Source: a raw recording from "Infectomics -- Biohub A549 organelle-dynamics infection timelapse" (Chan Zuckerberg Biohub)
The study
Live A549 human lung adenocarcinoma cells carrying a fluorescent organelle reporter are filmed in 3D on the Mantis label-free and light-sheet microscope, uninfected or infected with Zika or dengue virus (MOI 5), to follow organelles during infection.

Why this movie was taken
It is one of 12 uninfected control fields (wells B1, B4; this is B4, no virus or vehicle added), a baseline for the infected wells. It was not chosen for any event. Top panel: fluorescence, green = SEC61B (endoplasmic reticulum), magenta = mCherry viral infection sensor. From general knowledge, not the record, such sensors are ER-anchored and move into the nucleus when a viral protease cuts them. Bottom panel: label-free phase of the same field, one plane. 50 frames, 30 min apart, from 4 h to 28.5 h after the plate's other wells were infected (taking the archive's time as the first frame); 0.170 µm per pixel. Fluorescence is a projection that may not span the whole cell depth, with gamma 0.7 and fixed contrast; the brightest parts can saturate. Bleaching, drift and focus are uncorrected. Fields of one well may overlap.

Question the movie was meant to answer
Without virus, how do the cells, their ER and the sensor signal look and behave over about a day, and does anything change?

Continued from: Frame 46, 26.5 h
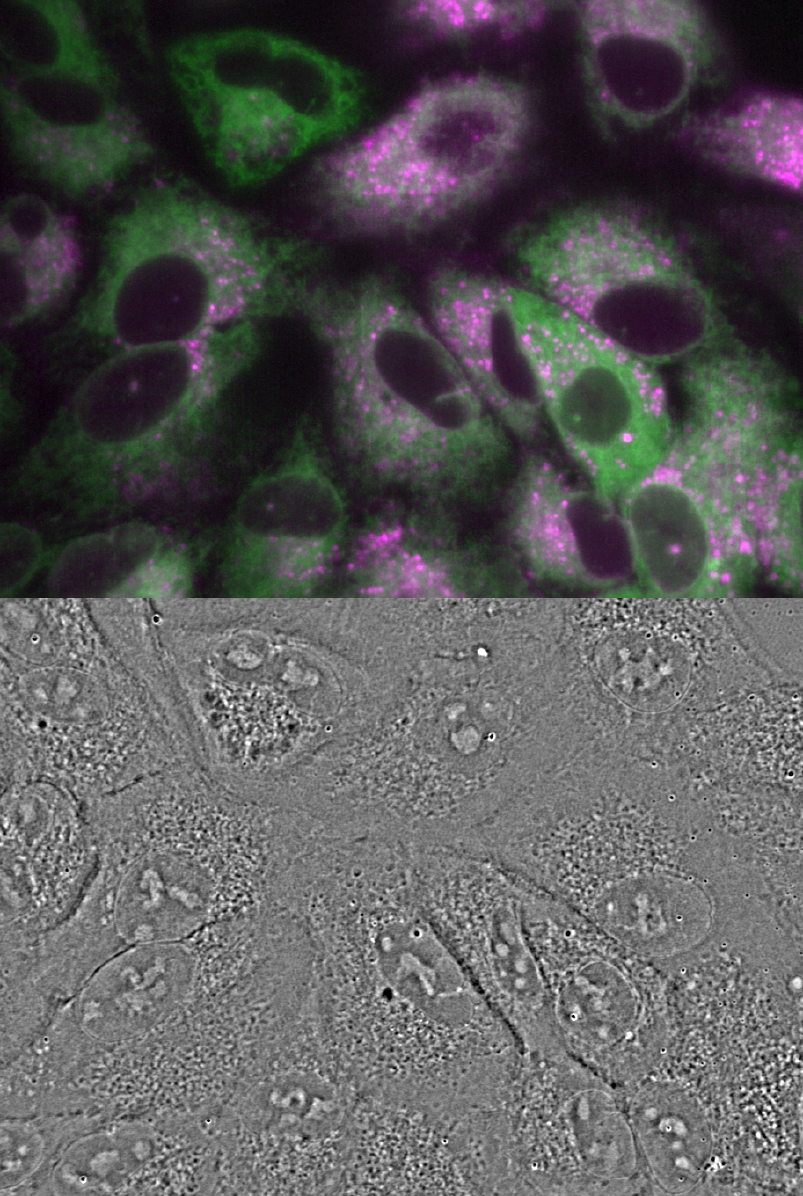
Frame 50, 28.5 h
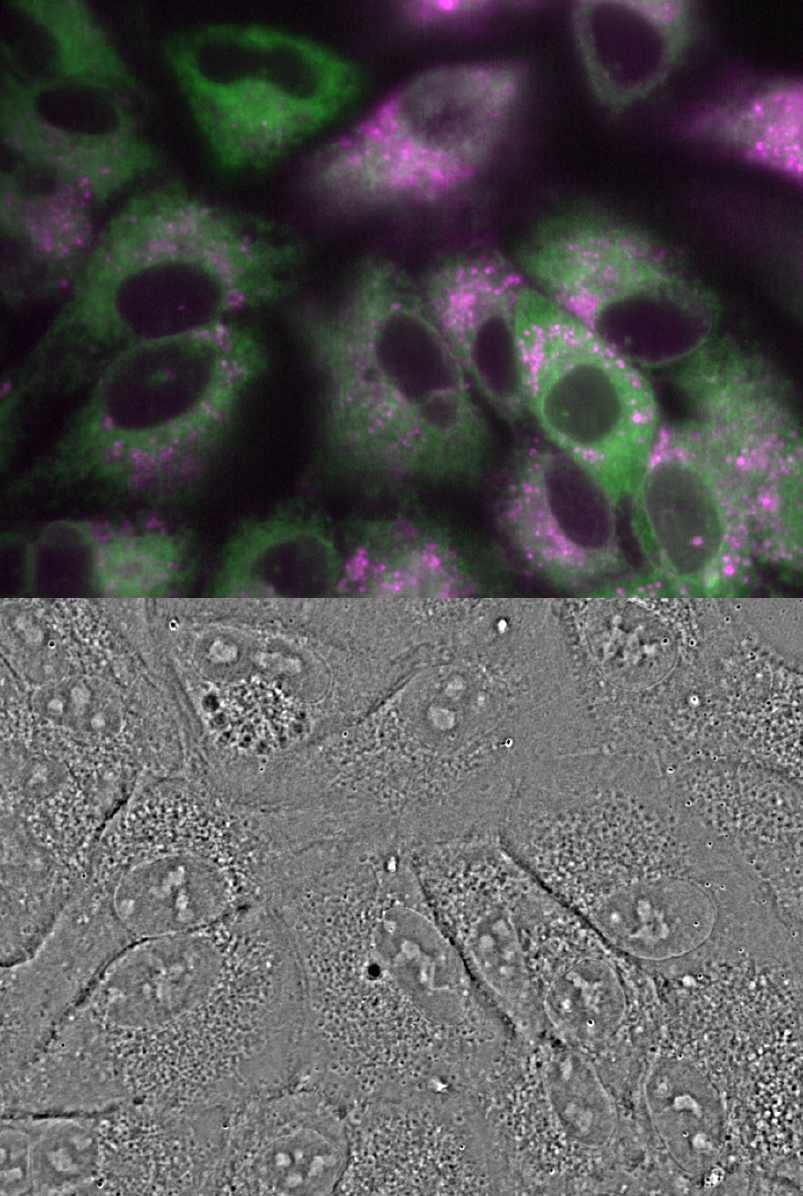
The crowded cells end the day still crawling in interphase, with local squeezing relieved in places. No new division is visible, though a rounded cell edge shows at the lower border at 27.5 h, too far out of view to tell mitosis from detachment. The older daughter's nucleus broadens from a sliver to an oval from 27.5 h, and the cell below it moves clear as its notched nucleus smooths. A gap opens there beside the bright cell's ER-filled tip. Changing neighbour pressure probably shaped both nuclei reversibly, though focus may add to the widening. The youngest daughter's nucleus travels more than 10 µm away from the field centre.

The folded nucleus's small lobe becomes a nearly closed SEC61B-rimmed circle, yet phase does not show two clearly separate nuclei. The SEC61B-rich cell's large inclusions reappear, favouring focus over dispersal. At the left border the two small nuclei persist as the cytoplasm flattens, further supporting division.

Puncta remain cytoplasmic; one spot tracks with a nucleus, perhaps in an overlying fold. Over the day, uninfected cells moved, divided and folded their nuclei without sustained sensor accumulation in nuclei.

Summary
Uninfected A549 cells turn a sparse layer into a crowded one while each keeps an ER continuous with its nuclear envelope. Early on (4–8.5 h) they crawl, ruffle and retract processes, and two compact cells lose their shared link by 6 h. Where fronts meet, advance stalls (8.5–10.5 h). One cell then breaks away by 16 h, as contact inhibition and repolarisation would produce. Three cells round up and divide (about 11–11.5, 17–17.5 and 20.5–21 h), and a fourth at the left border probably does (25–26 h). Daughters flatten within about an hour, with ER again bordering compact nuclei. Division and incoming cells fill the field, so by 20–28.5 h cells slide along one another and nuclei change shape, probably under neighbour pressure. Sensor mCherry has a dim pool following the ER and nuclear rim and a bright pool of cytoplasmic puncta, commonly beside one face of the nucleus, where a centrosome-Golgi region probably lies. Repeated apparent ER shrinkage and recovery mostly tracked focus.

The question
Largely answered for the sensor, partly for the ER. Without virus, cells remain motile and capable of division. ER stays perinuclear and spread, apart from its reorganisation in mitosis. In nuclei sharp enough to measure, median mCherry stays at roughly 0.5–0.65 of the surrounding ER level all day, with no upward trend. In one dengue field of this dataset it reaches about 1 by 8.5 h and 1.6–3.7 at the later times sampled, so the sensor can report infection and its absence here is meaningful; a related ER-anchored reporter begins entering nuclei about 8 h after dengue infection (PMC9640912). The weak nuclear haze exceeds what blurred ER alone should give, since SEC61B falls to about 0.1–0.25 in the same nuclei; it may be blurred puncta or a small free pool. What changes is crowding, cell shape and cell identity, as cells enter and leave; I saw no clear cell death. Baseline trends in ER amount or total sensor cannot be judged, because focus shifts (around 7, 16.5 and 22 h), bleaching, saturation and changing cells confound intensity.

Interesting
1. One nucleus keeps a SEC61B-lined fold or small lobe from about 4 to 28.5 h, and two of the three cells seen dividing clearly had deeply notched or cleft nuclei beforehand. The first is probably a stable envelope invagination (fairly confident); such folds were also highly stable through interphase in other cells (PMC9243388). Folds are common here in cells that did not divide, so any link to mitosis is a guess. Lamin and DNA labels in 3D, with many nuclei tracked to division, would test both.

2. The bright sensor puncta have no SEC61B counterpart, although the dim sensor pool does follow the ER. They are probably lysosomes holding acid-resistant mCherry after ER turnover (moderate confidence), though aggregates are possible. If so, uninfected turnover could alter sensor readouts. LAMP1 co-labelling, autophagy inhibition and blots for free mCherry would test this.

3. The folded-nucleus cell is packed with coarse, refractile granules from about 4.5 to 22 h but looks finer-grained from about 24 h, while another cell keeps large inclusions that may indent its nucleus. The granules could be lipid droplets being consumed, but focus could explain the loss (low confidence). Neutral-lipid dye with phase z-stacks and a lipase inhibitor would distinguish these, and separate droplets from vacuoles.

